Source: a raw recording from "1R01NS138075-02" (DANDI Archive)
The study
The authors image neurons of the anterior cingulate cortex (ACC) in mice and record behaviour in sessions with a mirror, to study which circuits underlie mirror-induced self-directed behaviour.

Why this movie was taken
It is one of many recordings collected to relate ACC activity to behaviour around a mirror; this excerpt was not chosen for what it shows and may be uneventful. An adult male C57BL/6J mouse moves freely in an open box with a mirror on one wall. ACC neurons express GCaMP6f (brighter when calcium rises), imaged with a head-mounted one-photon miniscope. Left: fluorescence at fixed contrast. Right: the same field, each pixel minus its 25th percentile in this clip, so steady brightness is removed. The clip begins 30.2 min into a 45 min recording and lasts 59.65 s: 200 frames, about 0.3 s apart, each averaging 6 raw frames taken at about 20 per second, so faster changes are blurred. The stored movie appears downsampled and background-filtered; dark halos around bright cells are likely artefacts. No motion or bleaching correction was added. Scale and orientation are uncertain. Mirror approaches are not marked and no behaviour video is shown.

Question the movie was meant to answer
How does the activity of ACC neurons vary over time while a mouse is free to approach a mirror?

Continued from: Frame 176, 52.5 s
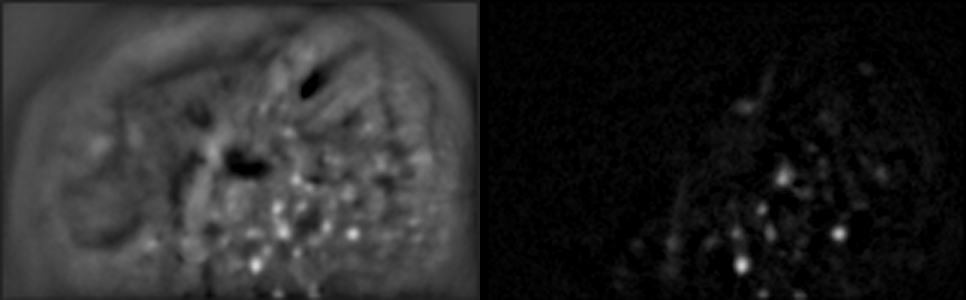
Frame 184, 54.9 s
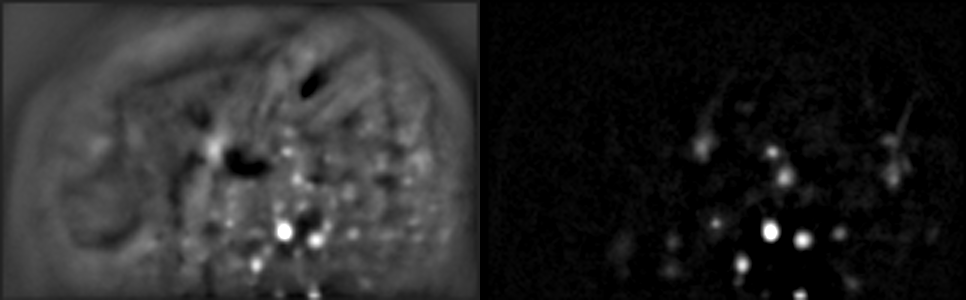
ACC activity passes from the strong near-side neuron to two close neighbours deeper in the cluster, with all three active together for a time. The near-side cell strengthens until about 53.4–53.7 s, then fades. Meanwhile, one neighbour is clear by 53.4 s; the other, weak until then, brightens sharply from 53.7 s and becomes the strongest cell by 54.6 s. Both keep climbing or stay high to 54.9 s, so they probably continue firing, through mutual excitation or shared input. A third cell beyond them fades throughout, which argues against common recruitment of the whole neighbourhood. Weak cells near the strong pair also vanish, but the filter's dark halo could hide them, so this is poor evidence for inhibition.

The formerly tapered source dims until about 54.0 s, then brightens as a round body, strengthening the case for a soma; a cell beside it emerges by 54.6 s. The gap-side source and an outer-edge group also grow, but their attached streaks suggest that slight movement contributes.

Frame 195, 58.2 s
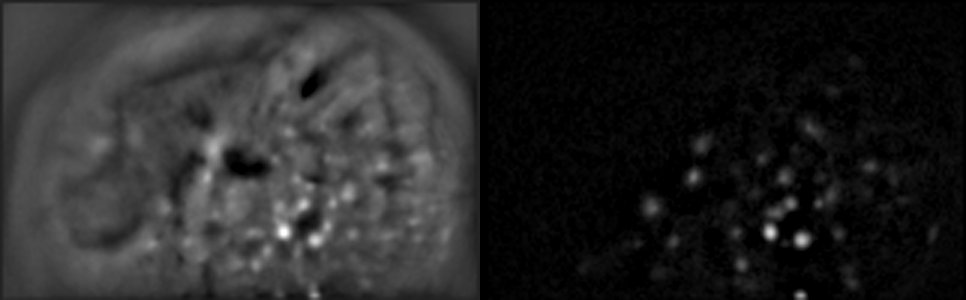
ACC activity spreads from the two dominant neurons into a weaker, wider set, with two more handovers between touching cells. The brightest neuron dims gradually, while its partner stays strong until about 56.4 s and then follows, so firing probably tapers in both. Against the first, a cell emerges by 55.5 s and peaks near 56.1 s; its outer neighbour, first faint at 56.1 s, is the brighter by 57.6 s. It starts rising while the dominant pair is still strong, so a receding dark halo alone is unlikely to explain it.

Farther out, a neuron emerges beside the cell first seen at 54.6 s and outshines it by 56.1 s before both fade. Local excitation or staggered shared input could produce either sequence.

The gap-side source outlasts its streak, favouring real activity, whereas the outer-edge group mostly fades with its own, so movement may have contributed more there. Two cells near the gap join from 56.1 s and remain raised at 58.2 s, as fainter responses appear across the cluster.

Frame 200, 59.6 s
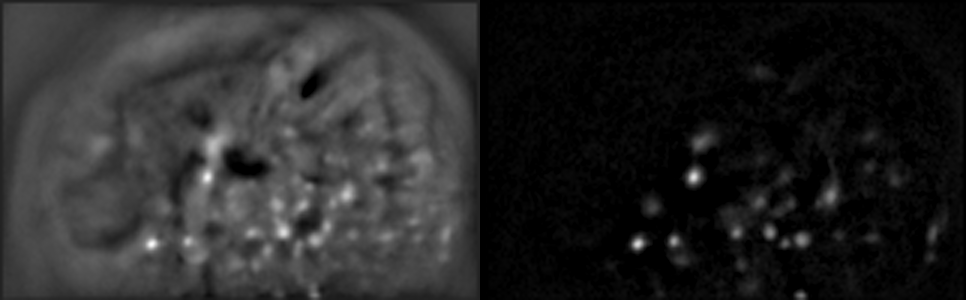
ACC activity moves away from the two neurons that were strongest at 58.2 s, which fade gradually, to a set closer to the large dark gap and along the near side. Four cells begin rising by 58.5 s, then diverge: two near-side neurons peak around 58.8–59.1 s and decline, a small cell between the fading pair peaks near 58.8 s and slowly dims, and an outlying near-side cell climbs to 59.6 s. The gap-side neuron stays level until 58.8 s, then brightens strongly, probably in a new bout, while its lower neighbour dims. A grouped start with separate courses would fit shared input followed by individual firing, but chance could also group four onsets.

Across the cluster, a compact source strengthens from 58.5 s, with a curved streak attached that is still visible at 59.6 s. Slight movement passes at 58.8–59.1 s, but the streak is present before and after it and follows the path of the lower part of the line seen at 42.0 s. The source is therefore probably a soma, perhaps with a dendrite. A central diffuse glow appears by 59.4 s, perhaps out-of-focus cells or neuropil.

The clip thus ends with turnover still under way, its relation to the mirror unknown.

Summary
ACC pyramidal neurons excite one another and distant targets while inhibitory cells usually keep firing sparse; GCaMP6f reports the calcium that enters when a neuron fires. Throughout the minute, a small, changing subset of the population was active. About half a dozen neurons were bright at 0 s, and most had faded by 3.3 s as others rose. More neurons joined than left from about 5 s, activity was broadest near 8.4 s (about 18 sources), then narrowed to a strong central ensemble around 11.4 s, which wound down by 15.0 s. Later phases alternated between a few dominant cells (25.5, 30.9 and 46.2 s) and broader, weaker sets (39.3 and 58.2 s). Some neurons stayed bright for seconds, probably through continued firing, while others rose and weakened within about a second. Several returned in the same place, including cells beside the large dark gap. Onsets were mostly staggered, sometimes grouped, and never one population-wide burst. Turnover was still under way at 59.6 s.

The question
The movie answers this partly. It clearly shows how activity varies: different neurons dominate at 0, 11.4, 30.9, 46.2 and 59.6 s, and only about a third of the sources active at one moment are still active 3 s later. Stationary neighbours changing in opposite directions, as at 11.4–15.0 s and 33.0–34.2 s, show that movement or a global change in signal cannot explain most of this; the tissue shifts by less than half a stored pixel. The movie does not show whether the mirror matters. Approaches are unmarked, behaviour is unseen and there is no mirror-free comparison, so no rise can be assigned to attention, self-directed behaviour or locomotion. One minute also cannot separate mirror-related activity from ongoing ACC dynamics. Synchronised behaviour video and repeated approaches are needed.

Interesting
1. Touching or adjacent neurons repeatedly hand over activity (33.0–34.2, 37.8–38.7, 46.8–48.9 s). I am fairly sure the cells are separate, but the order need not mean anything: close neighbours start one after another about as often as when each trace is shifted randomly in time (62 against 59 pairs). Local excitation exists in ACC, where paired recordings find pyramidal cells that excite one another (PMC2770551), but a chance sequence is enough here. Test it over the full session, then stimulate single cells under two-photon imaging.

2. Some neurons fade over several seconds, and some return within seconds (15.6–18.6 s). Slow fading alone is weak evidence of firing, since the typical transient takes about 1.4 s to halve here and 1.3–1.5 s in two other mice, so expression, calcium load or neighbouring light may set that pace. Cells that take about 2.5–4 s (the gap-side cell from 26.1 s, the near-edge cell from 27.6 s and one cluster cell from 48.6 s) more probably keep firing. I am moderately sure. Spike inference, electrophysiology and a faster indicator would test it.

3. Distant neurons sometimes start nearly together and then diverge (4.8, 20.1 and 58.5 s). Shared input is possible, but my confidence is low: such coincidences are no more common than in the time-shifted traces (321 against 319 pairs). One minute is too short to settle it, because the comparison would detect shared starts reliably only if about a quarter of onsets were involved. Test it with onset statistics over the full session, imaging of input axons and silencing of those inputs.

